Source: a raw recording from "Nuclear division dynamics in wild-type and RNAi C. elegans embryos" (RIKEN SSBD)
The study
A collection of 3D time-lapse DIC recordings of early C. elegans embryos, either wild type (N2) or with one gene silenced by RNAi, made to measure nuclear division dynamics. The record lists two chc-1 RNAi recordings and several wild-type ones.

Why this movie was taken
It is one recording of the collection, of a single embryo after RNAi of chc-1 (T20G5.1), the gene for clathrin heavy chain. It was not chosen for what it shows and may be uneventful. Imaging is label-free DIC: there are no fluorescent markers, and grey levels reflect optical relief, not the amount of any molecule. The six panels are six focal planes of the same embryo, 3.5 µm apart, in reading order, so a nucleus can pass from one panel to the next. There are 180 frames, 40 s apart, from 0 to 119.3 min; time since fertilisation is not recorded. Scale is 0.158 µm per pixel in the record; each frame was shrunk. Anterior is not marked. Each frame was divided by its median brightness, so overall brightness changes cannot be interpreted. 21 frames are missing and appear black. No wild-type embryo is shown alongside.

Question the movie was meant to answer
When and where do nuclei divide in an early embryo after chc-1 RNAi, and do timing, position or orientation differ from wild type?

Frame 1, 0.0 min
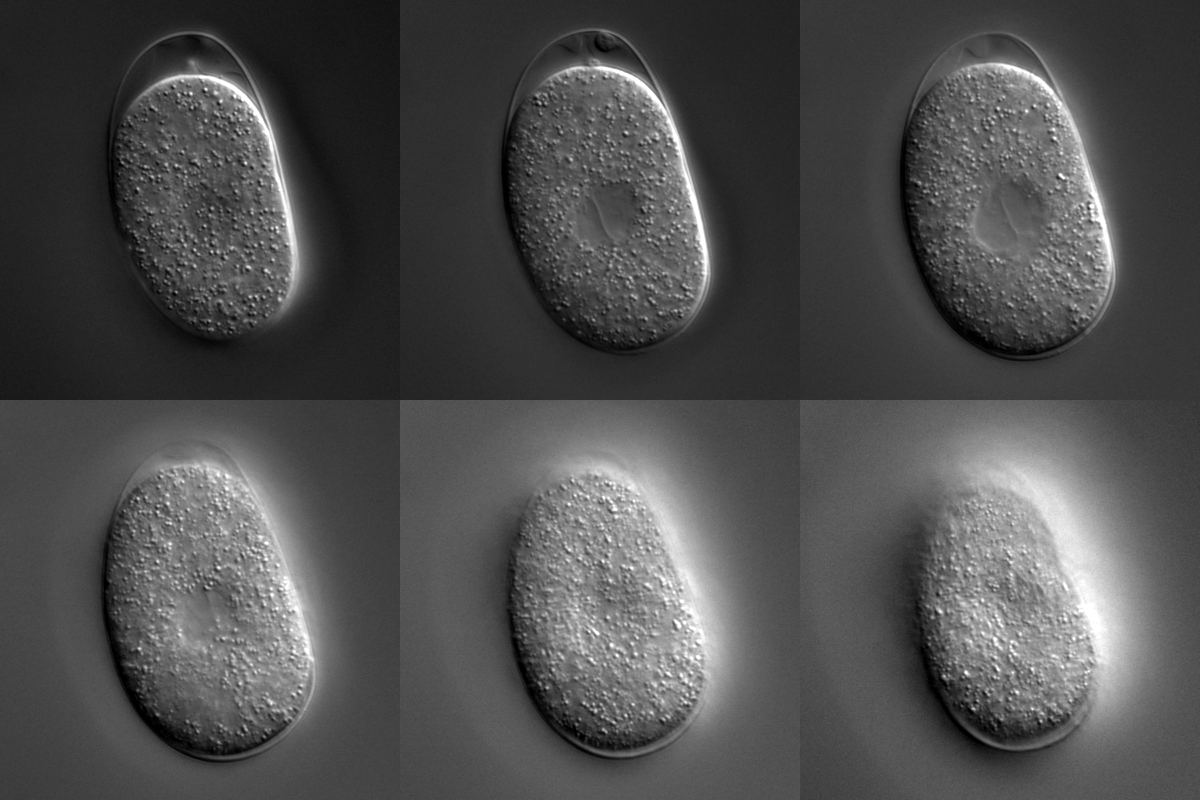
This is a one-cell *C. elegans* embryo, filled with refractile yolk and lipid granules and enclosed in its eggshell. DIC shows the nuclei as smooth areas because granules are excluded from them. In wild type, the sperm brings in the centrosomes, and their microtubules draw the maternal pronucleus to the paternal one. The pair then moves to the centre and rotates until the centrosomes lie along the anterior-posterior axis. A spindle forms and is pulled posteriorly, giving a larger AB and a smaller P1 cell.

Clathrin heavy chain coats endocytic vesicles, and in other studies of this embryo its loss weakened actomyosin cortical tension and disturbed centrosome positioning. The recording can therefore test whether division timing, place or axis changes after chc-1 RNAi.

The two pronuclei have already met, probably shortly before mitosis: they press together near the cell centre, with their envelopes visible as a line between them. That line runs roughly along the long axis, so the centrosomes, normally seated at its ends, have probably completed most of their rotation, though they are not resolved here. Small bodies in the gap at one pole may include a polar body, which would suggest that pole is anterior. The cell has no furrow, and meeting and centring have evidently succeeded despite the RNAi.

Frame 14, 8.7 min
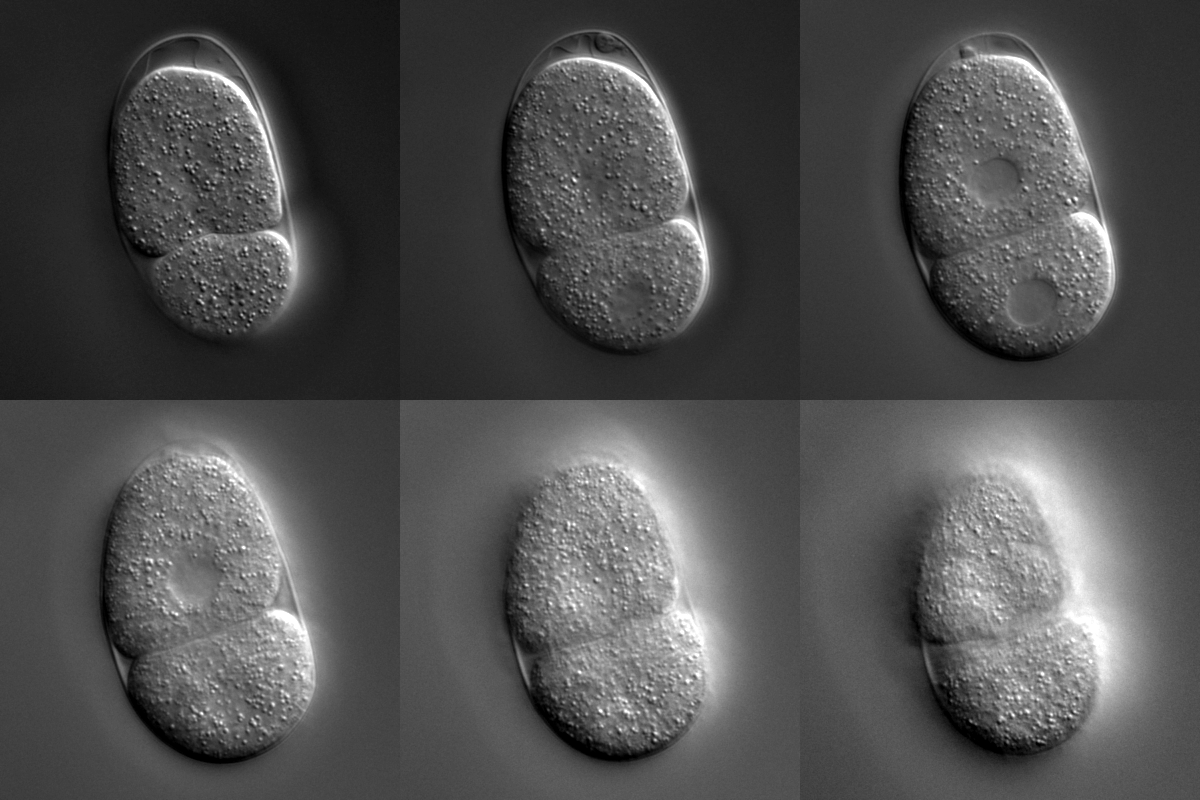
The zygote has completed its first mitosis and asymmetric cytokinesis. By 1.3 min the line between the pronuclei was gone and their outline had blurred, so nuclear envelope breakdown had begun or finished. At 2.0 min the granule-poor zone has lengthened along the long axis to about twice its width, probably the spindle region, and the cell has no furrow. Anaphase and early furrowing fall in the missing frames at 2.7-4.0 min. By 4.7 min deep clefts indent both flanks, and a long, narrow clear band runs through both halves, probably the late anaphase spindle. Small nuclei are forming beside the new boundary by 5.3-6.0 min. The larger cell is probably AB, on the presumed polar-body side, and the smaller P1, supporting that end as anterior and implying that polarity and posterior spindle displacement worked despite the RNAi.

The daughter nuclei then swell and their spacing roughly doubles by 8.7 min, as they move from beside the boundary toward their cell centres. Swelling probably reflects nuclear import and chromatin decondensation; centrosome-linked microtubules probably draw them inward. AB's cortex ruffles at 7.3 min, when the deeper cleft is still curved, then both smooth out, probably as cortical actomyosin relaxes. No division defect is evident.

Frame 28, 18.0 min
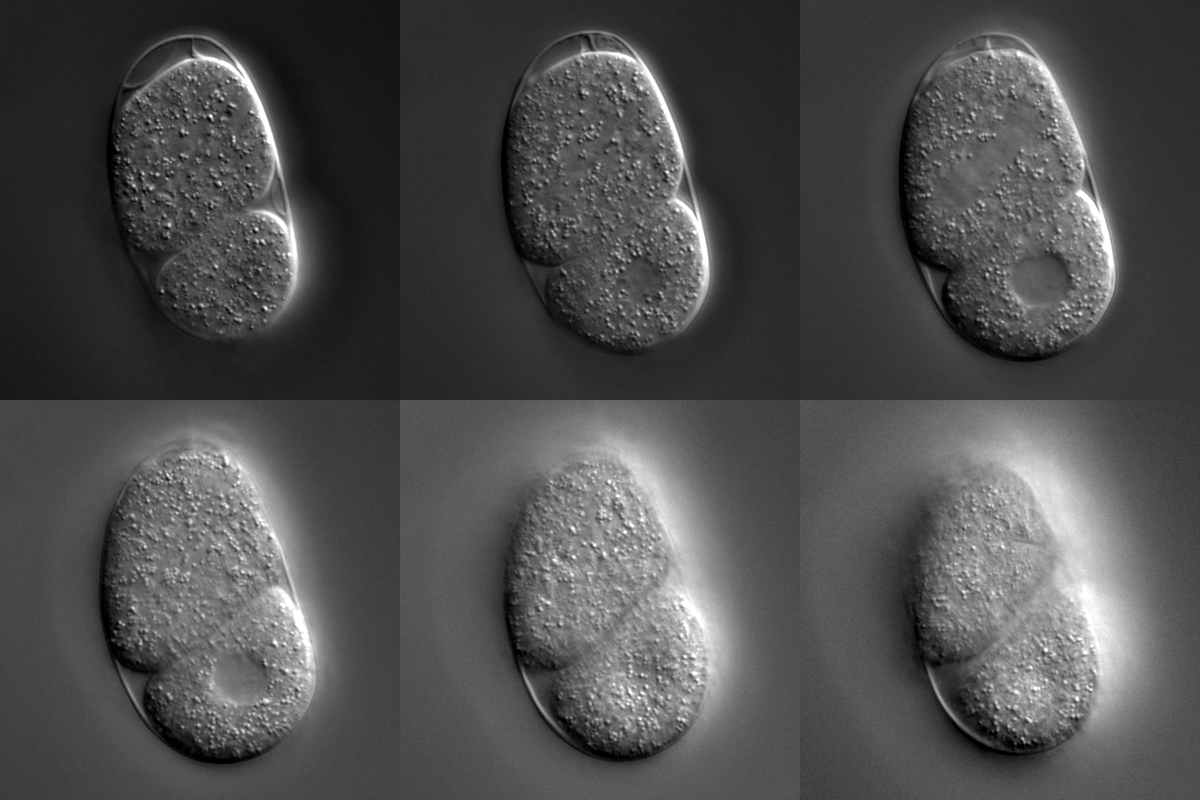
AB has entered mitosis ahead of P1. AB's nucleus keeps swelling and is still bounded at 14.7 min, but by 16.7 min its outline has dissolved into an ill-defined granule-poor zone, so the envelope broke down in between. P1's nucleus is still intact at 18.0 min, a lag of at least 1.3 min. In wild type AB also leads, through PAR-dependent enrichment of mitotic activators such as PLK-1 in AB and a stronger replication checkpoint in P1.

By 18.0 min AB's clear zone is stretched obliquely, probably a spindle in or near anaphase. The AB-P1 boundary, nearly transverse until 16.7 min, tilts abruptly with it: AB extends posteriorly along one side while P1 slips to the other. This fits AB elongating inside a confining shell and skewing, which in wild type reveals the dorsal-ventral axis. No clear furrow is visible.

P1's nucleus drifts to the posterior cortex by 12.0 min, then recentres, probably pulled by its centrosomal microtubules; rotation itself is unresolved.

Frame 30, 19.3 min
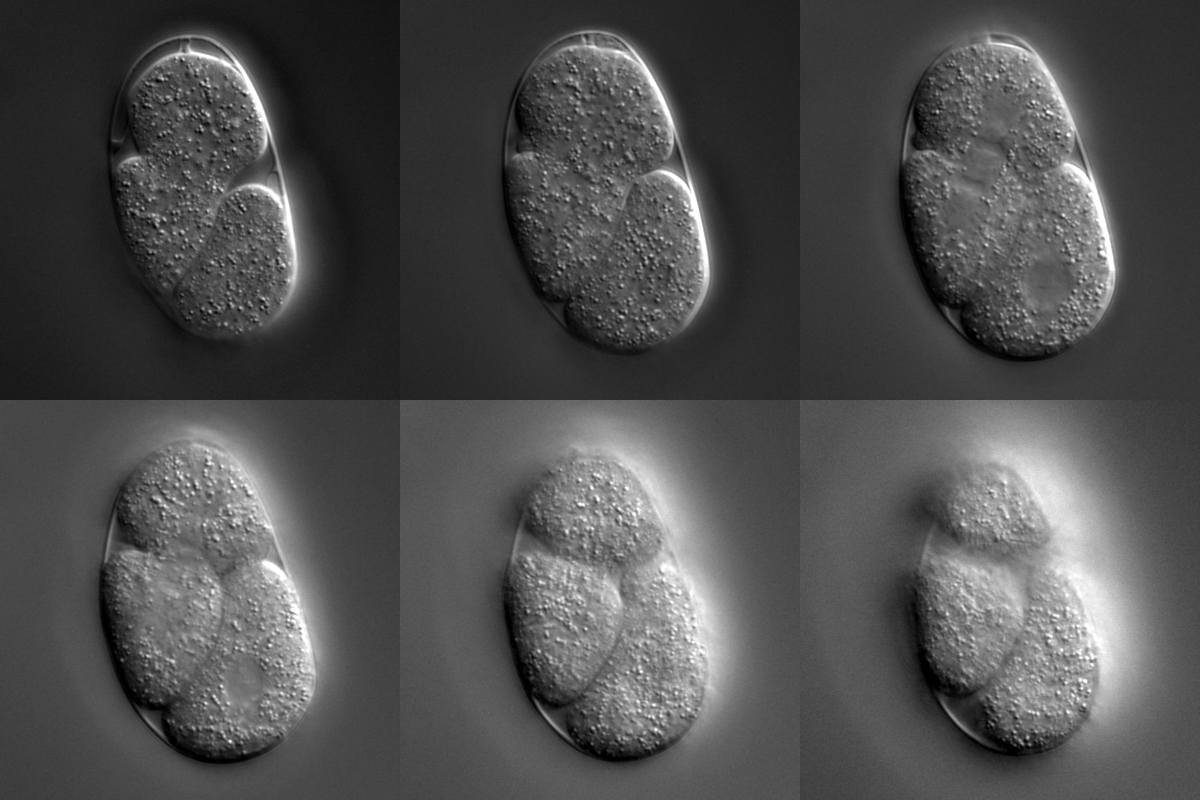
AB is now cleaving into ABa, in front, and ABp, pushed back along P1's flank. At 18.7 min a shallow indentation marks AB's free side; by 19.3 min the furrow is deep, so most of the visible ingression takes under a minute. It lies between two smooth zones, probably the separated spindle poles, with a granule-poor bridge between them that is probably the midzone. In other work, midzone and astral signals activate RhoA, which drives actomyosin contraction here. Closure is lopsided: the daughters look separate in the last two focal planes but remain continuous in the first ones, so cytokinesis is unfinished.

P1 slides and stretches forward on the opposite side, its tip nearing ABa. Its boundary with AB steepens, foreshadowing a rhomboid arrangement; ABp's side is presumably dorsal. P1's nucleus is still clear at 18.7 min but has a fainter outline at 19.3 min, perhaps nearing envelope breakdown. Furrowing evidently proceeds despite the RNAi.

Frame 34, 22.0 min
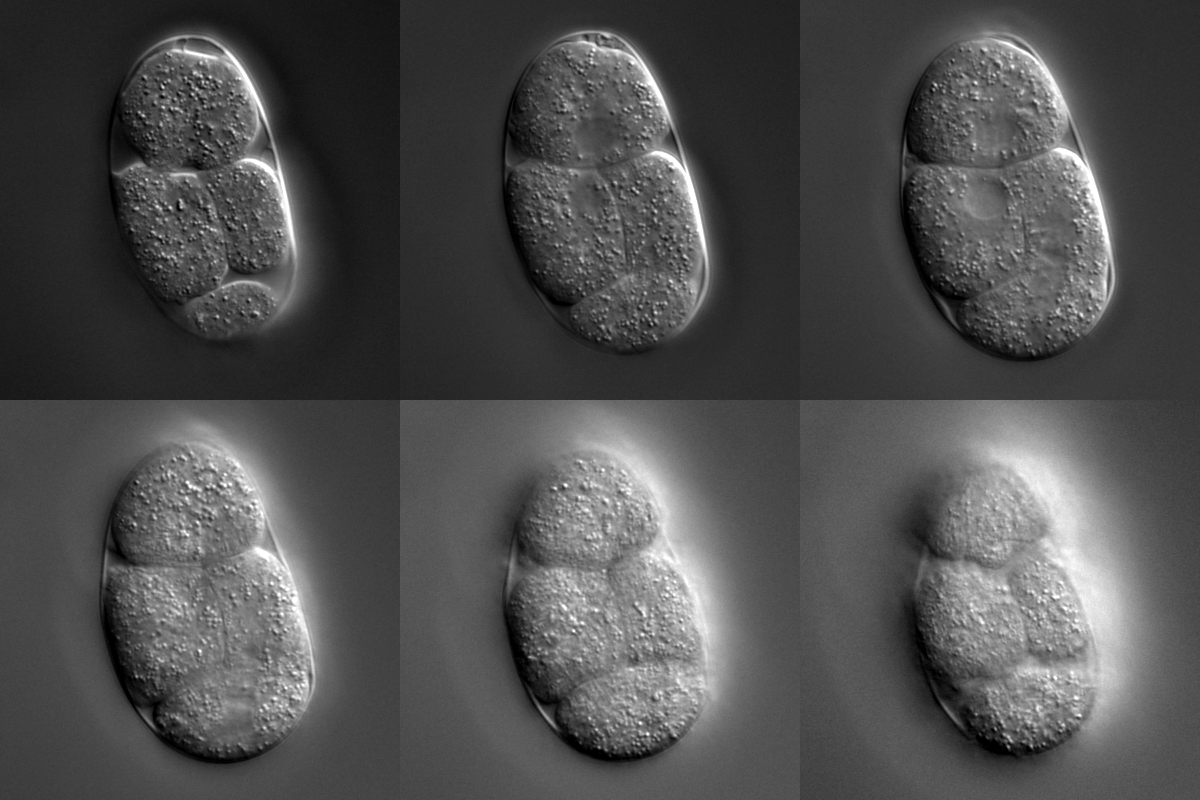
P1 is now cleaving into EMS, alongside ABp, and P2 at the posterior end, bringing the embryo to the four-cell rhomboid arrangement. P1's clear zone lengthens and loses its outline by 20.7 min, consistent with a mitotic spindle along the long axis. Indentations appear at 21.3 min, and by 22.0 min clefts separate the daughters in the outermost focal planes, while the middle planes still show continuous cytoplasm: the ring is closing inward from the surface. Furrowing follows AB's by about 2.6 min, preserving the AB-first order. This axis suggests that P1's centrosomes rotated successfully despite the RNAi.

ABa and ABp are sealing off and returning to interphase, with new nuclei visible by 20.7 min beside their shared boundary. ABp's posterior edge touches nascent P2; in wild type, this contact lets P2's APX-1 activate GLP-1/Notch in ABp, distinguishing it from ABa. Signalling itself is not visible here.

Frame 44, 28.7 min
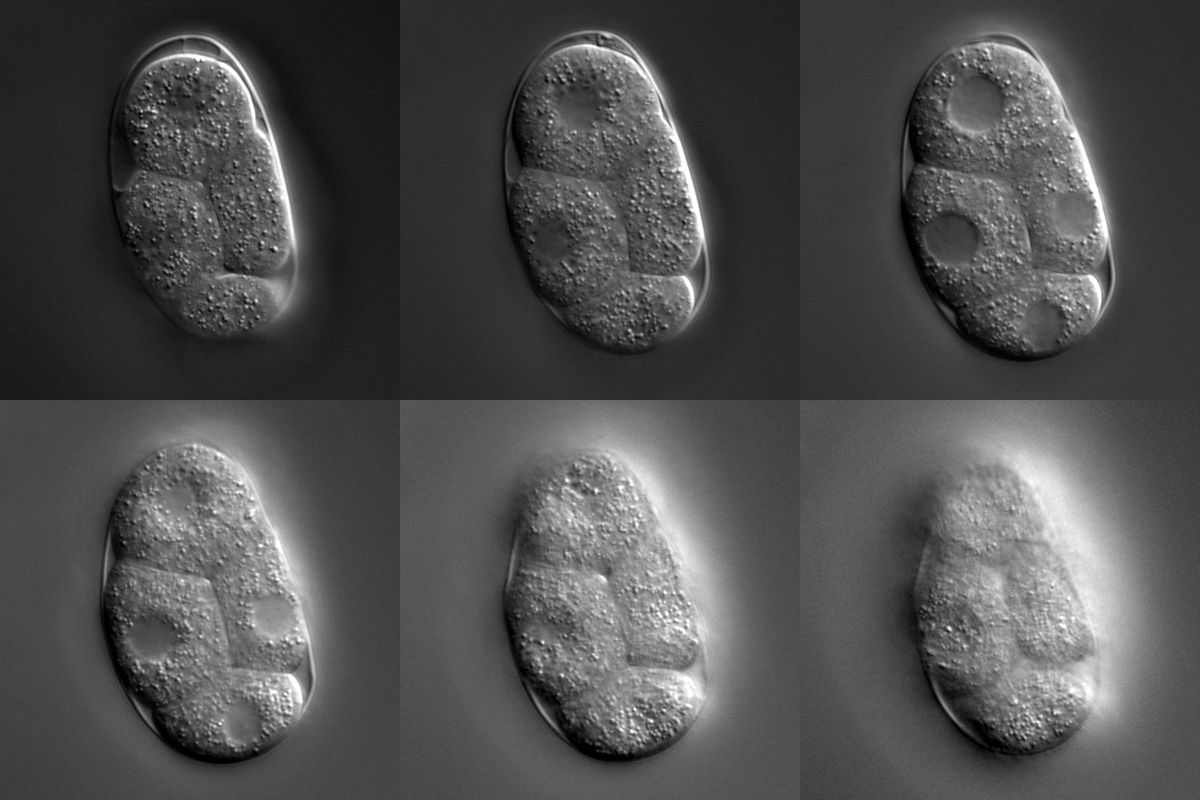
The embryo is now in four-cell interphase, rebuilding and centring its nuclei while its cells press together. P1's cytokinesis has visibly advanced by 23.3 min: a boundary separates EMS from P2, and small nuclei have re-formed on either side of it. All four nuclei then enlarge, probably through import and chromatin decondensation, with DNA replication likely under way though invisible in DIC. ABa's and ABp's nuclei stay ahead in size, consistent with their earlier division.

The nuclei also leave their division planes. ABa's moves anteriorly and deeper toward the middle planes, ABp's posteriorly and outward, and EMS's toward its free, presumably ventral, side, probably positioned by centrosomal microtubules.

The rounded cells flatten against one another and EMS spreads forward along ABa, probably as cortical tension falls and adhesion, cadherin-based in other work, widens contacts. Every nucleus remains bounded at 28.7 min, so no cell has visibly entered the next mitosis, and nuclear re-formation and centring proceed despite the RNAi.

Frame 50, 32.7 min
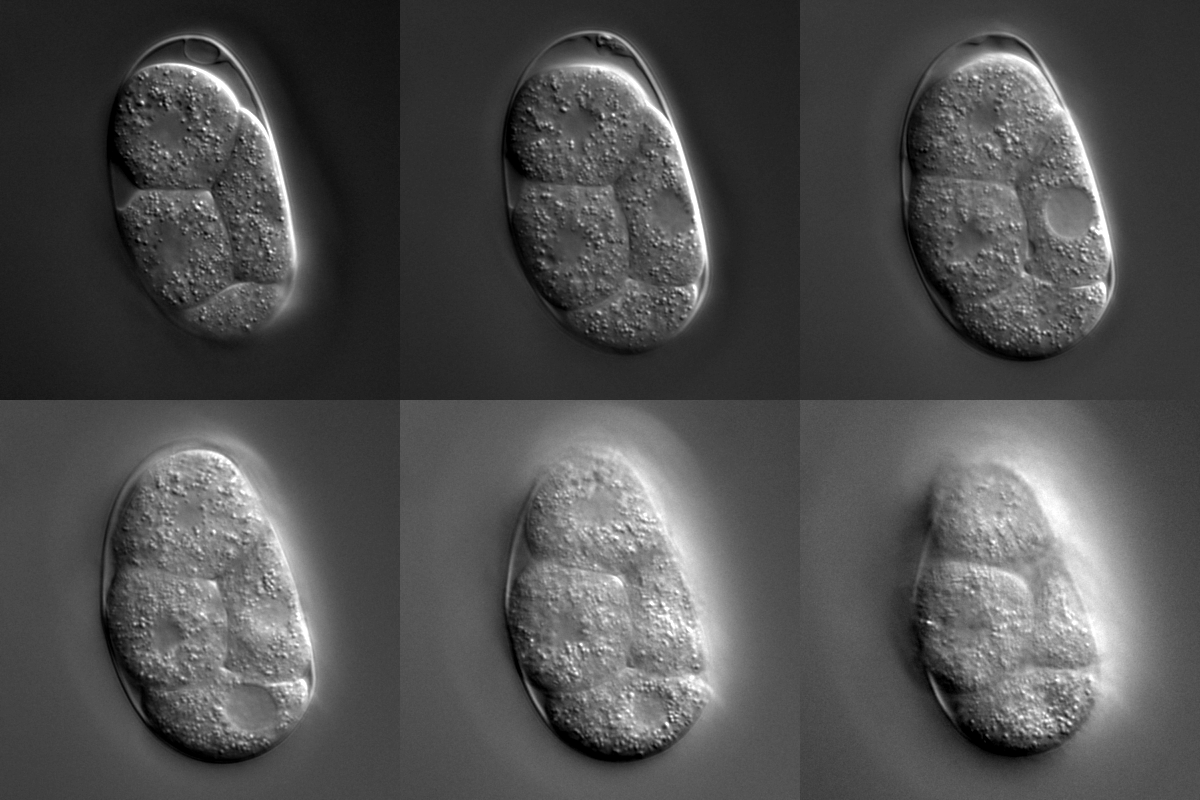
ABa and ABp have entered mitosis nearly together, ahead of EMS and P2. Both AB nuclei are still bounded at 30.7 min and lose definition between 31.3 and 32.0 min, leaving small, irregular granule-poor patches by 32.7 min, so their envelopes have probably broken down. EMS and P2 keep round, sharply bounded nuclei, preserving the AB-first order and the AB sisters' wild-type-like synchrony.

ABa and ABp round up as they enter mitosis, fastest after 32.0 min: ABa draws back from the anterior eggshell, and ABp bulges against its neighbours with a crisp, convex edge in the deepest plane. This probably reflects rising actomyosin tension, so any cortical weakening by the RNAi has not prevented it. Clear patches span several planes in both cells, perhaps because the spindles lie along the viewing axis, as wild-type left-right divisions would here; no spindle is resolved.

Meanwhile EMS's nucleus enlarges and shifts toward the first planes, while P2's moves deeper and slightly toward EMS.

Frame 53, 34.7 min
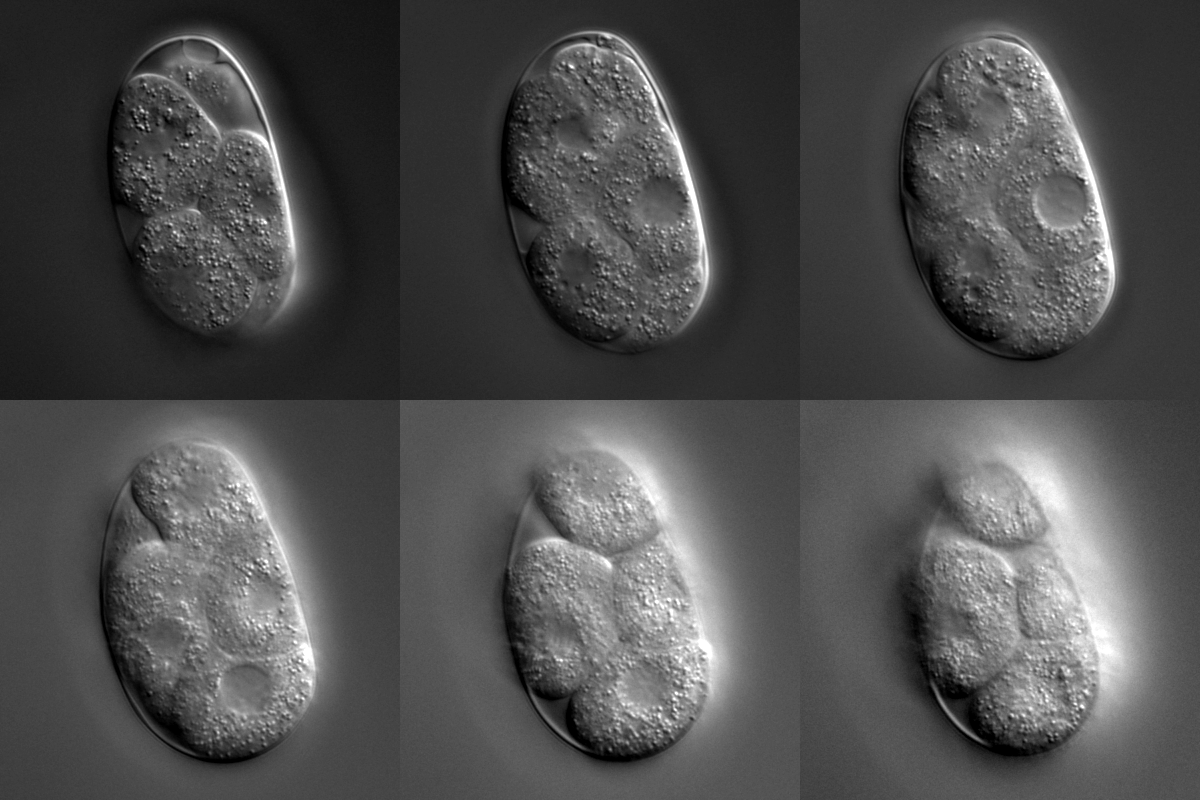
ABa and ABp are now in anaphase-cytokinesis, dividing mainly through the embryo's thickness, which supports the earlier guess that their spindles lay along the viewing axis. By 33.3 min each cell is skewing: its part in the first planes moves posteriorly while its deeper part moves or stays anteriorly. By 34.7 min ABa has a front, deep lobe separated by a cleft from a rear, shallower lobe, and ABp's shallow lobe overlies P2, which slides out of the first plane. Cytoplasm still looks continuous in middle planes, so cytokinesis is probably unfinished.

Both cells skew in the same sense. In wild type, chiral actomyosin flows tilt these spindles so that left daughters lie anteriorly; if the image is not mirrored and later panels are farther from the viewer, the deep side is left and handedness looks normal despite the RNAi.

EMS and P2 keep sharply bounded nuclei, so both remain before envelope breakdown, lagging the AB cells by at least two minutes.

